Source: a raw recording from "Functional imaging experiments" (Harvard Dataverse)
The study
Two-photon imaging of one mushroom body output neuron type per fly (MBON03, MBON04 or MBON22) in 27 tethered Drosophila, each recorded in five 5-min trials (alone, before, during, after-1h, after-2h). Flies were single- or group-housed; some were never given a second fly.

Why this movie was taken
It is one recording of many, not chosen for what it shows. This adult female, head-fixed on an air-supported ball, was single-housed and never given a second fly (inferred from the label "iso-alone"). This is epoch 4 of 5, alone, 1 h after epoch 3; epoch 1 is the fly's control. MBON03 (MBON-beta'2mp) neurites express GCaMP6s and tdTomato. Three panels show one field: top, green, GCaMP6s (calcium); middle, GCaMP6s dF/F, black (0 or less) through purple and orange to pale yellow (1.5 or more), F0 being each pixel's 20th percentile in this movie, with dim pixels damped; bottom, magenta, tdTomato, calcium-insensitive. Single plane, 0.311 µm/pixel, orientation unknown; 300 frames, 1.00 s apart, 0 to 300.6 s, each the mean of 8 raw frames. No timed stimulus; walking not shown. Rigidly aligned and smoothed; edges may be reflection-filled. Focal drift, deformation and bleaching are uncorrected, so changes shared with tdTomato may not be calcium. The authors excluded the first minute because scan onset appeared to affect fluorescence.

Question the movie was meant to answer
Does the calcium signal in these neurites change over five minutes without a timed stimulus and, if so, when, where, and is it shared with tdTomato?

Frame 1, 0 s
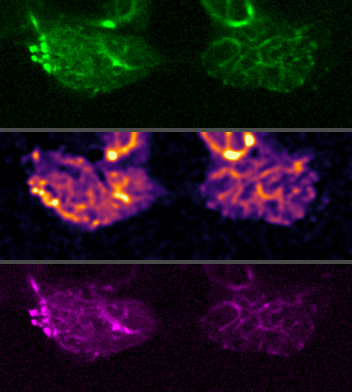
MBON03 is a mushroom body output neuron. From other work, its dendrites in the β'2 compartment collect input from Kenyon cells, which carry sensory signals, while dopaminergic neurons innervating that compartment adjust those synapses. Its glutamatergic axons carry the result onward to neuropil outside the lobes, where it can bias behaviours such as approach or avoidance. GCaMP6s reports calcium that enters as the neurites depolarise, and tdTomato marks the same membranes regardless of calcium. With no timed stimulus in this single-housed fly, the recording probes MBON03's ongoing activity.

Two fine, branched arbors, probably one per hemisphere, flank the unlabelled midline, and smooth, looping processes lie beside each. I cannot tell dendrite from axon in this single plane. The neurites begin in an apparently raised calcium state: dF/F is well above baseline across both arbors and reaches the top of the scale in parts of the loops. Those loops hold little tdTomato, so their strong GCaMP6s probably reflects more than neurite thickness, although the ratio of reporter expression could differ. The beads at one arbor's outer edge and its central branch are bright in both markers, so much of their raw brightness is structural. Because scan onset can alter fluorescence and later bleaching would lower F0, this start may overstate activity.

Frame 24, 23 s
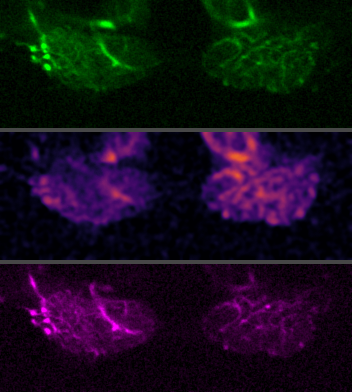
MBON03's calcium jumps within 2 s of scan onset and then decays on both sides, probably a response to the scan itself rather than a spontaneous bout. dF/F peaks at 1-2 s, near 0.7 in the beaded arbor and 0.9 in its partner, and falls to about 0.3 by 20 s, while tdTomato drops only about 10%; most of the fall is therefore calcium. This fly's other recordings open with the same rise and decay. Laser light might excite the fly's visual system, since MBON-β'2mp is implicated in visual memory (PMC4273436), but nothing here identifies the route. The time constant of roughly 7 s is far longer than isolated GCaMP6s transients (about 0.7 s in mouse sensory neurons, PMC5898788), so drive probably dwindles rather than stopping at once.

At 15 s the loops brighten as both arbors and their tdTomato dim and the branch pattern changes, so that is refocusing. At 22 s, however, the arbor opposite the beads rises alone from about 0.3 to 0.5, with tdTomato up only about 4% and its branches unchanged, and remains higher at 23 s. That brief event is probably real one-sided calcium entry, so the two MBON03 cells, one per hemisphere, need not fire together.

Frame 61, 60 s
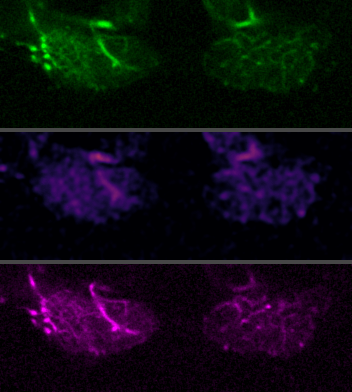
MBON03 fires two bilateral bouts, so its activity waxes and wanes without a timed cue instead of simply running down. At 27 s the tissue jolts: beads and loops light up as arbor tdTomato dips and its branches change. One second later calcium fills both arbors, from about 0.2 before the jolt to 0.5 in the beaded arbor and 0.4 in its partner, while tdTomato is within about 6% of its level before the jolt. Most of this rise is therefore calcium. The beaded arbor then fades while its partner peaks again near 35 s, which hints that the hemispheres share drive but weight it differently.

The loops brighten again at 39-42 s as the arbors weaken; their tdTomato rises too, so local motion may explain part of it.

Both arbors sink by 51 s and then fire again, reaching about 0.4 on both sides at 56 s with little tdTomato change. By 60 s they have lost half or more of that, probably as input wanes. The loops dim with their tdTomato at the same time, so refocusing exaggerates their loss. All this lies within the excluded first minute, and tdTomato has declined slowly since the start, so part of the downward trend may be bleaching or drift.

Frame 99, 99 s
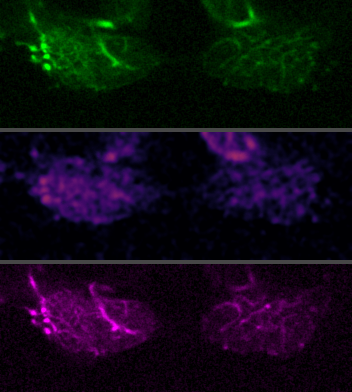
MBON03 keeps cycling between active and quiet states beyond the excluded first minute, so scan onset alone cannot explain its fluctuations. Both arbors recover modestly to 0.25-0.3 by 68 s, and then one weakens while the arbor with the edge beads stays near 0.25 until about 80 s. By 84-86 s both sides fall almost to baseline, deeper than the 60 s low, while tdTomato remains largely steady. A shared loss of excitatory drive, or inhibition, would probably produce such a bilateral lull.

At 87 s the tissue shifts and the beads light up first. Calcium then fills the beaded arbor to about 0.4 by 89 s and its partner to about 0.27 by 90 s, while tdTomato is within a few per cent of its earlier level, so this sharp bout is mostly calcium. It is half gone by about 93 s in both arbors, and the beaded arbor rises again from 98 s.

The loops stay near baseline at 92-95 s while the arbors are active, and light up only by 99 s. This favours separate calcium control in different neurite compartments, although their weak tdTomato falls and recovers by about 10% over the same seconds and leaves focus as an alternative.

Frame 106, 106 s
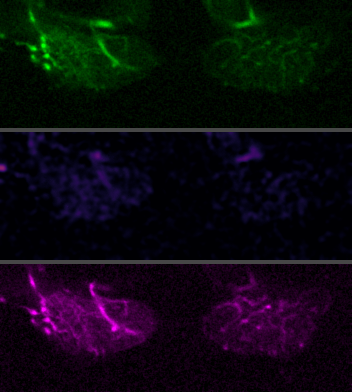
MBON03 drops out of its active bout into another bilateral lull, probably because excitatory drive is withdrawn or inhibition arrives. The loops beside the opposite arbor peak near 100 s, then they and that arbor decline. The arbor with the edge beads dips at 102 s, rebounds to about 0.25 by 104 s, then loses about 60% of that within 2 s. This is faster than the decline of the first minute, so firing probably drops fairly abruptly there, although some calcium remains at 106 s. The lag between sides again suggests shared drive with unequal strength or duration.

tdTomato stays bright across both arbors, so their dimming is mainly calcium. The edge beads dip and partly recover with their arbor before going dark by 106 s; their tdTomato outlines also shrink, so focus probably exaggerates their final loss. A neurite lateral to the beads appears in both markers, so it is more likely moving into the plane than activating. One loop's bend keeps slight dF/F, with some change in its tdTomato shape.

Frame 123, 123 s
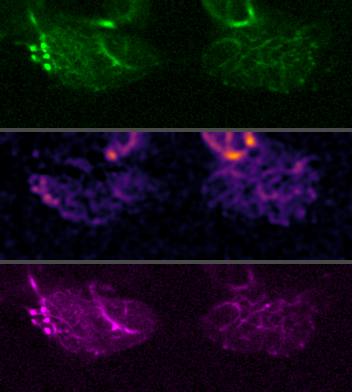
MBON03 falls silent on both sides, then switches back on within about 1 s of a tissue jolt, probably because a shared excitatory drive returns or inhibition lifts. The arbor with the edge beads keeps a little calcium until about 112 s, so its activity tapered rather than stopping outright near 106 s. By 115-119 s both arbors sit at baseline and the loops stay dark, while tdTomato still outlines them clearly, so this is a real calcium low.

At 120 s only the beads and patches of the loops show raised dF/F. tdTomato dims in both arbors, the central branch shortens and the loops change shape, so those signals are probably refocusing. At 121 s the tissue has largely settled and calcium already fills both arbors, rising further by 123 s and more in the one opposite the beads. tdTomato there ends only about 8% above its level before the jolt, far less than the calcium rise, so that spread is mostly reactivation; the stronger loop signal mixes calcium with the shift. The fly may have moved, shifting the brain as MBON03 restarted, but walking is not shown.

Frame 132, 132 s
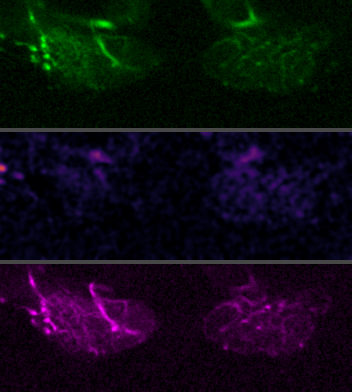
MBON03's new bout peaks at about 126-127 s and then subsides on both sides, probably because shared excitatory drive is brief or inhibition ends it. The arbor opposite the edge beads and its loops respond more strongly, about 0.35 against 0.27 in the arbors, with parts of the loops reaching the top of the scale at 126 s. By 132 s the beaded arbor is near baseline, while its partner keeps a faint residue. This repeated asymmetry fits common drive with unequal strength. The fall is steady, with a time constant near 4 s, slower than isolated GCaMP6s transients in mouse sensory neurons (PMC5898788). Firing therefore probably tapered over several seconds, although calcium built up in a long bout may also clear slowly.

By 129 s the plane has shifted: in tdTomato the central branch lengthens and the beads shrink, so losses in beads and loops are partly refocusing. The arbors, however, still hold calcium then and lose it afterward with tdTomato nearly steady, so their silencing is mostly real. The bright spot lateral to the beads also carries tdTomato, so it probably moved into focus. Lulls near 106 s and now both accompany shifts, consistent with linked movement but not proof of it.

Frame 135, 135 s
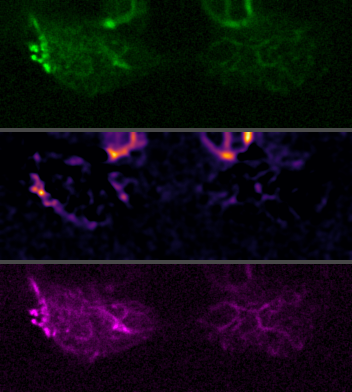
MBON03 stays quiet while the brain tissue moves under the focal plane, so the bright signals at 135 s are probably not a new bout. By 133 s the residual calcium in the arbor opposite the edge beads has nearly gone, completing the bilateral lull as drive stays low. From 134 s, dF/F jumps in the loops, in the beads and lower rim of their arbor, and along the central branch, but the interiors of both arbors stay at or below baseline. In tdTomato the long central branch gives way to a short one with a small ring, the opposite arbor shows a different branching pattern, and the spot lateral to the beads disappears, so different neurites have come into the plane.

The loops near the top of the scale without arbor activation weaken my suggestion at 99 s of separate calcium control there. Body or head muscle movement could displace the brain; if so, movement need not reactivate MBON03.

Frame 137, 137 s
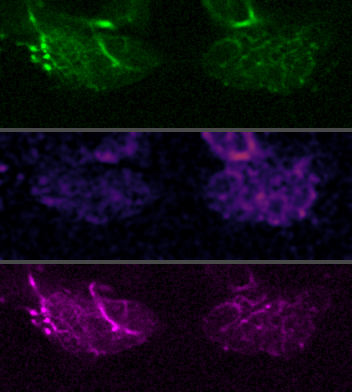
MBON03 begins to fire again, and more strongly in the arbor opposite the edge beads, probably because shared excitatory drive returns or inhibition lifts. At 136 s the tissue settles back: in tdTomato the long central branch and the opposite arbor's earlier branch pattern return, so part of the first faint dF/F rise could be refocusing. From 136 to 137 s, however, tdTomato is nearly unchanged while dF/F spreads through the whole opposite arbor and, more weakly, its partner. That step is mostly calcium entry, and it repeats the asymmetry of the previous bout.

The loops drop from near the top of the scale to moderate levels as the arbors brighten, which supports reading their 135 s peak as displacement. Reactivation again follows a tissue shift within seconds, as near 120 s, so my remark that movement need not reactivate MBON03 may have been premature. A shared arousal or motor-related input could drive both, but that is a guess without the walking record.

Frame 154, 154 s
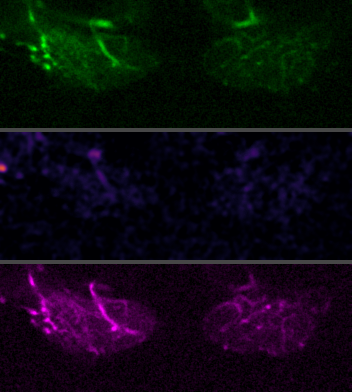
MBON03's weak reactivation fades by 140 s, then a larger bout builds and ends, probably because excitatory drive returns briefly. Both arbors regain calcium by 143 s. This time the arbor with the edge beads responds more strongly, reaching about 0.4 at 147-148 s against 0.3 in its partner, which holds signal about as high at 151 s. So the side bias can reverse, and my reading at 132 s of a repeated asymmetry from unequal strength was too fixed; the balance of input, or of excitability, probably varies between bouts.

Parts of the loops reach the top of the scale at 145 s and decline as the beaded arbor peaks. Unlike at 135 s, both arbors are active too, so calcium probably contributes, although small tdTomato changes leave some refocusing possible.

By 154 s both sides are near baseline over persistent tdTomato, so this lull is mostly real. The decline takes about 6 s, with a time constant of 4-5 s, so firing probably tapered after 148 s rather than stopping at the peak. The central branch's faint residue may be slower clearance or slight refocusing.

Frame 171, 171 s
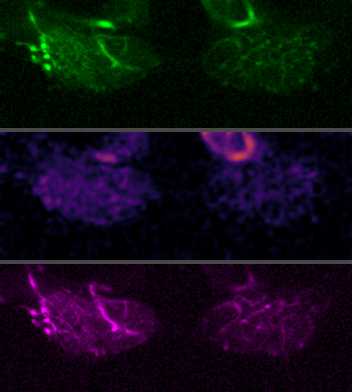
MBON03 fires one weak bout, falls silent and restarts, probably because a shared drive comes and goes while its balance between hemispheres varies. Calcium rises by 157 s and is higher at 160 s, more in the arbor opposite the edge beads, then is almost gone by 163 s. At 165 s even the loops are near baseline while tdTomato still outlines both arbors, so this lull is mostly real.

At 168 s only the beads and parts of the loops exceed baseline, and the arbors are still silent. The upper central branch weakens in tdTomato, so this is probably refocusing. By 171 s both arbors regain calcium without brighter tdTomato, now more strongly on the beaded side. That repeats the 120-123 s order of shift, then reactivation, and the changed bias supports input or excitability that varies between bouts. The loop beside the weaker arbor is the brightest structure, probably mixing calcium with displacement.

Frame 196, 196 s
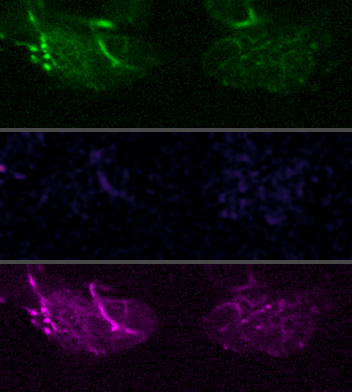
MBON03 ends one bout, fires another and falls silent, probably because shared drive returns while its balance between hemispheres changes. The arbor with the edge beads holds its calcium at 175 s, both sides weaken by 179 s, and at 180 s they are near baseline as the tissue shifts. The brief low is partly refocusing, because tdTomato dims too, especially in the arbor opposite the beads. At 181 s the beads and loops are bright while the arbor interiors stay dark; by 182 s calcium fills both arbors, about 0.22 on the beaded side and 0.14 in its partner, with tdTomato no brighter than before the shift. Reactivation thus again follows a tissue shift within about 1 s.

The partner then climbs without an intervening lull, matches the beaded arbor near 190 s at about 0.28, and is modestly stronger by 192 s. Side bias therefore changes within a bout as well as between bouts. The loops dim while both arbors stay active and the central branch is back in focus, which again points to displacement.

By 196 s both arbors are near baseline over persistent tdTomato. The beaded arbor falls first and its partner follows about 1 s later, over roughly 5 s in all, so firing probably tapered after 191 s. The central branch's faint residue may be focus or slower clearance.

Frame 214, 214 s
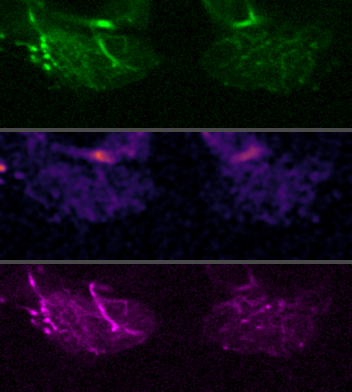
MBON03 goes quiet and then restarts on one side first, probably because excitatory input reaches the hemispheres unequally before both are recruited. By 199 s both arbors are at baseline while tdTomato still outlines them, so the lull is complete and mostly real. At 202 and 205 s only patches exceed baseline: first upper strips of the beaded arbor, then its beads and lower rim. As tdTomato also shows the upper central branch weakening by 205 s, these are probably refocusing.

By 208 s calcium fills the beaded arbor to about 0.18 while its partner stays silent, though tdTomato outlines both. This is a clearer one-sided activation than the brief one at 22 s, because the other arbor is at baseline, although a delayed shared drive also fits. The beaded arbor weakens by 211 s as its partner begins to rise, and both are moderately active by 214 s. The partner's tdTomato recovers by roughly 8% over those seconds, so refocusing adds to its rise, but its calcium signal grows by clearly more than that. The still brighter loops may include displacement.

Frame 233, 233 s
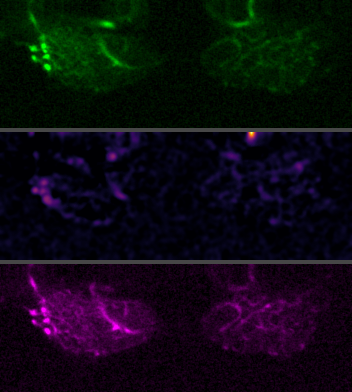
MBON03's activity dips, restarts strongly within a second or two of a tissue shift and then dies away over about 17 s, with one hemisphere outlasting the other, probably because shared drive tapers unequally. Both arbors weaken to below 0.1 at 216 s. At 217 s the tissue shifts: in tdTomato the upper central branch fades, so bright beads, rim and loops partly reflect refocusing. By 218 s calcium fills both arbors, about 0.34 in the one opposite the beads and 0.28 in the other, with tdTomato close to its level before the shift. This is another restart beside a shift.

The beaded arbor sinks to about 0.13 by 227 s while its partner stays above 0.2, and both fade after 228 s, reaching baseline only near 235 s. This is much slower than isolated GCaMP6s transients, so firing probably dwindles on both sides rather than stopping abruptly.

At 233 s the tissue shifts again, and dF/F shows mainly in beads, lower rim, central branch and one loop tip, while the arbor interiors are near baseline. As at 135 s, this is probably displacement during a developing lull. No bout follows this time, so tissue movement does not by itself guarantee reactivation.

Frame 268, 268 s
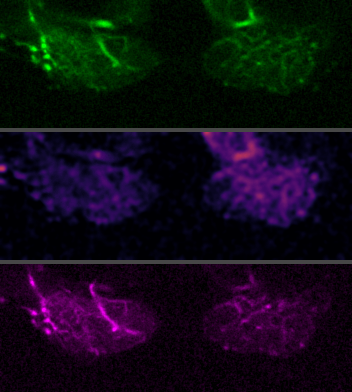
MBON03 falls into its longest lull so far, then restarts on both sides, probably because a shared drive stays low for over 20 s before returning. From about 236 to 262 s neither arbor shows appreciable dF/F, and between 245 and 256 s both sit darker than the surrounding noise. That darkness alone need not mean unusual inhibition: F0 is each pixel's 20th percentile, so the quietest frames must lie below it, and tdTomato has dimmed slightly since the 115-119 s low, which was about as deep opposite the beads. The silence itself is mostly calcium, as tdTomato still outlines both arbors and calcium later recovers.

The tissue is mostly still during the lull, which fits a link to movement or arousal; the fly may have been resting. But at 253 s it shifts for about one frame and the beads brighten while both arbors stay silent, so displacement alone does not restart MBON03.

At 260-261 s the beads and a loop tip brighten and the spot lateral to the beads vanishes, so the plane shifts again. Calcium returns opposite the beads from 264 s and in the beaded arbor about 1 s later. By 268 s it fills both, more strongly opposite the beads, with tdTomato nearly unchanged.

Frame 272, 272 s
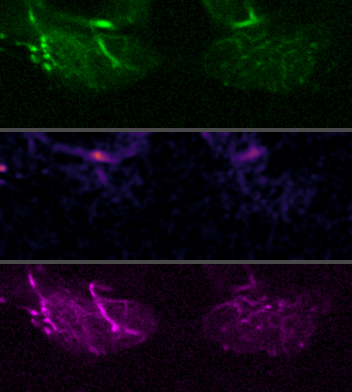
MBON03's bout ends on both sides within about 4 s, probably because its shared drive is brief or inhibition cuts it off. Calcium in the arbor opposite the edge beads is slightly lower at 269 s, much weaker at 270 s and only a faint residue by 272 s. The beaded arbor starts weaker, and its bead side fades slightly ahead of its midline side, with most calcium gone by 271 s. tdTomato stays about as bright in both arbors, so this silencing is mostly real. The time constant of about 3 s makes it one of the quickest declines here, though still slower than isolated GCaMP6s transients in other neurons, so firing probably fell steeply after 269 s.

The loops do not follow the arbors. Beside the beaded arbor, the loop brightens from about 268 to 272 s and stays high; on the other side, it fades more slowly than its arbor. However, between 269 and 272 s the first loop's tdTomato rises by about 10%, as much as its GCaMP6s, so it is probably moving into the plane rather than gaining calcium separately.

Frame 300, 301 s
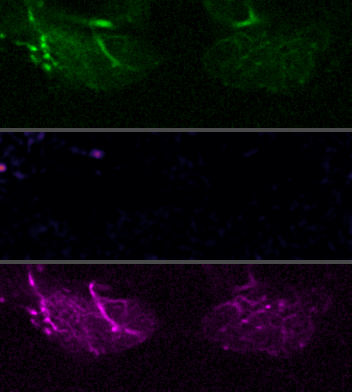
MBON03 ends the recording in a second long lull, probably because excitatory drive stays low or inhibition persists on both sides. Both arbors are near baseline by 277 s and show at most a faint flicker around 281 s. From 287 to 301 s they sit darker than the surrounding noise, as in the 245-256 s lull, while tdTomato keeps nearly the same branches. The absence of bouts is real, but the extra darkness is not good evidence for deeper silence: since that earlier lull tdTomato has dimmed by a further 5% or so, and the calcium signal relative to tdTomato is no lower now.

The loop beside the beaded arbor fades more slowly and is almost gone by 292 s, returning only faintly at the end with both arbors silent. Its tdTomato falls by about a quarter over the same time, so focus and bleaching explain much of that signal.

Over five minutes, then, MBON03 alternates between recurrent, mostly bilateral bouts and silence. tdTomato shares the tissue shifts and a slow decline of about 23%, but not the main arbor rises and falls.

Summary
MBON03, one cell per hemisphere (PMC4273437), pools Kenyon-cell input within β'2, where dopamine is known to adjust those synapses, and sends a glutamatergic output that can bias approach or avoidance. Here, without timed cues, calcium in its two arbors alternated between bouts and near-silence. It jumped at 1-2 s, probably a scan-onset response, and decayed over about 20 s. Further rises peaked near 28 and 56 s, and both arbors fell almost to baseline near 85 s. Later bouts peaked around 89-90, 98-104, 127, 137, 147, 159, 171-175, 190, 208-214, 218 and 268 s. The longest lulls were about 236-262 s and 277-301 s. Most bouts recruited both sides, probably through shared drive, but the stronger side changed, and near 22 and 208 s one arbor rose alone. Most declines took 4-8 s and one about 17 s, so firing probably tapered more often than it stopped abruptly. Tissue shifts, visible in tdTomato, often came just before restarts and created apparent signals in beads and loops.

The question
Yes, for the arbors: their calcium changed repeatedly, including after the excluded first minute. The rises from 85 to 90, 119 to 127 and 262 to 268 s, the one-sided rise at 208 s and the silence at 115-119 s show this best, because tdTomato changed little by comparison. tdTomato does share a slow decline of about 23% over the recording, so part of the downward trend is probably bleaching or drift. The edge beads, central branch and loops are answered only partly, because new neurites entered the plane, most clearly at 135 s. The 0 s tdTomato pattern resembles that displaced plane, so bead and loop brightness then is also partly focal. The movie therefore answers clearly when, and partly where. It does not show the cause, nor any effect of housing or epoch.

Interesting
First, the hemispheres usually share bouts, but the stronger side changes (opposite arbor at 137 s, beaded arbor near 148 and 208 s), even within one bout around 190 s. Common drive with changing local input or excitability could explain this. I am fairly sure of the asymmetry, less of its cause. Fast volumetric imaging with tdTomato correction, plus turning records, could test it.

Second, tissue shifts often precede restarts by 1-3 s (87, 120, 135, 168, 181 and 217 s). MBON03 may follow movement or arousal; activating a group of neurons that includes MBON-β'2mp is known to promote wakefulness (PMC4637407). But shifts at 233 and 253 s were followed by silence, and the link was not evident in this fly's 2 h recording, so confidence is low to moderate. Synchronised walking and proboscis video would test this, with cross-correlation and a GFP control.

Third, the opening jump recurs in the three other recordings of this fly that I compared, rising within 1-3 s and fading over tens of seconds, with a much smaller tdTomato change. It could be a visual or arousal response to the scan, or partly photophysical; confidence that it is tied to the scan is high, in its cause low. Scanning with the eyes shielded, and a GFP control, would distinguish these.

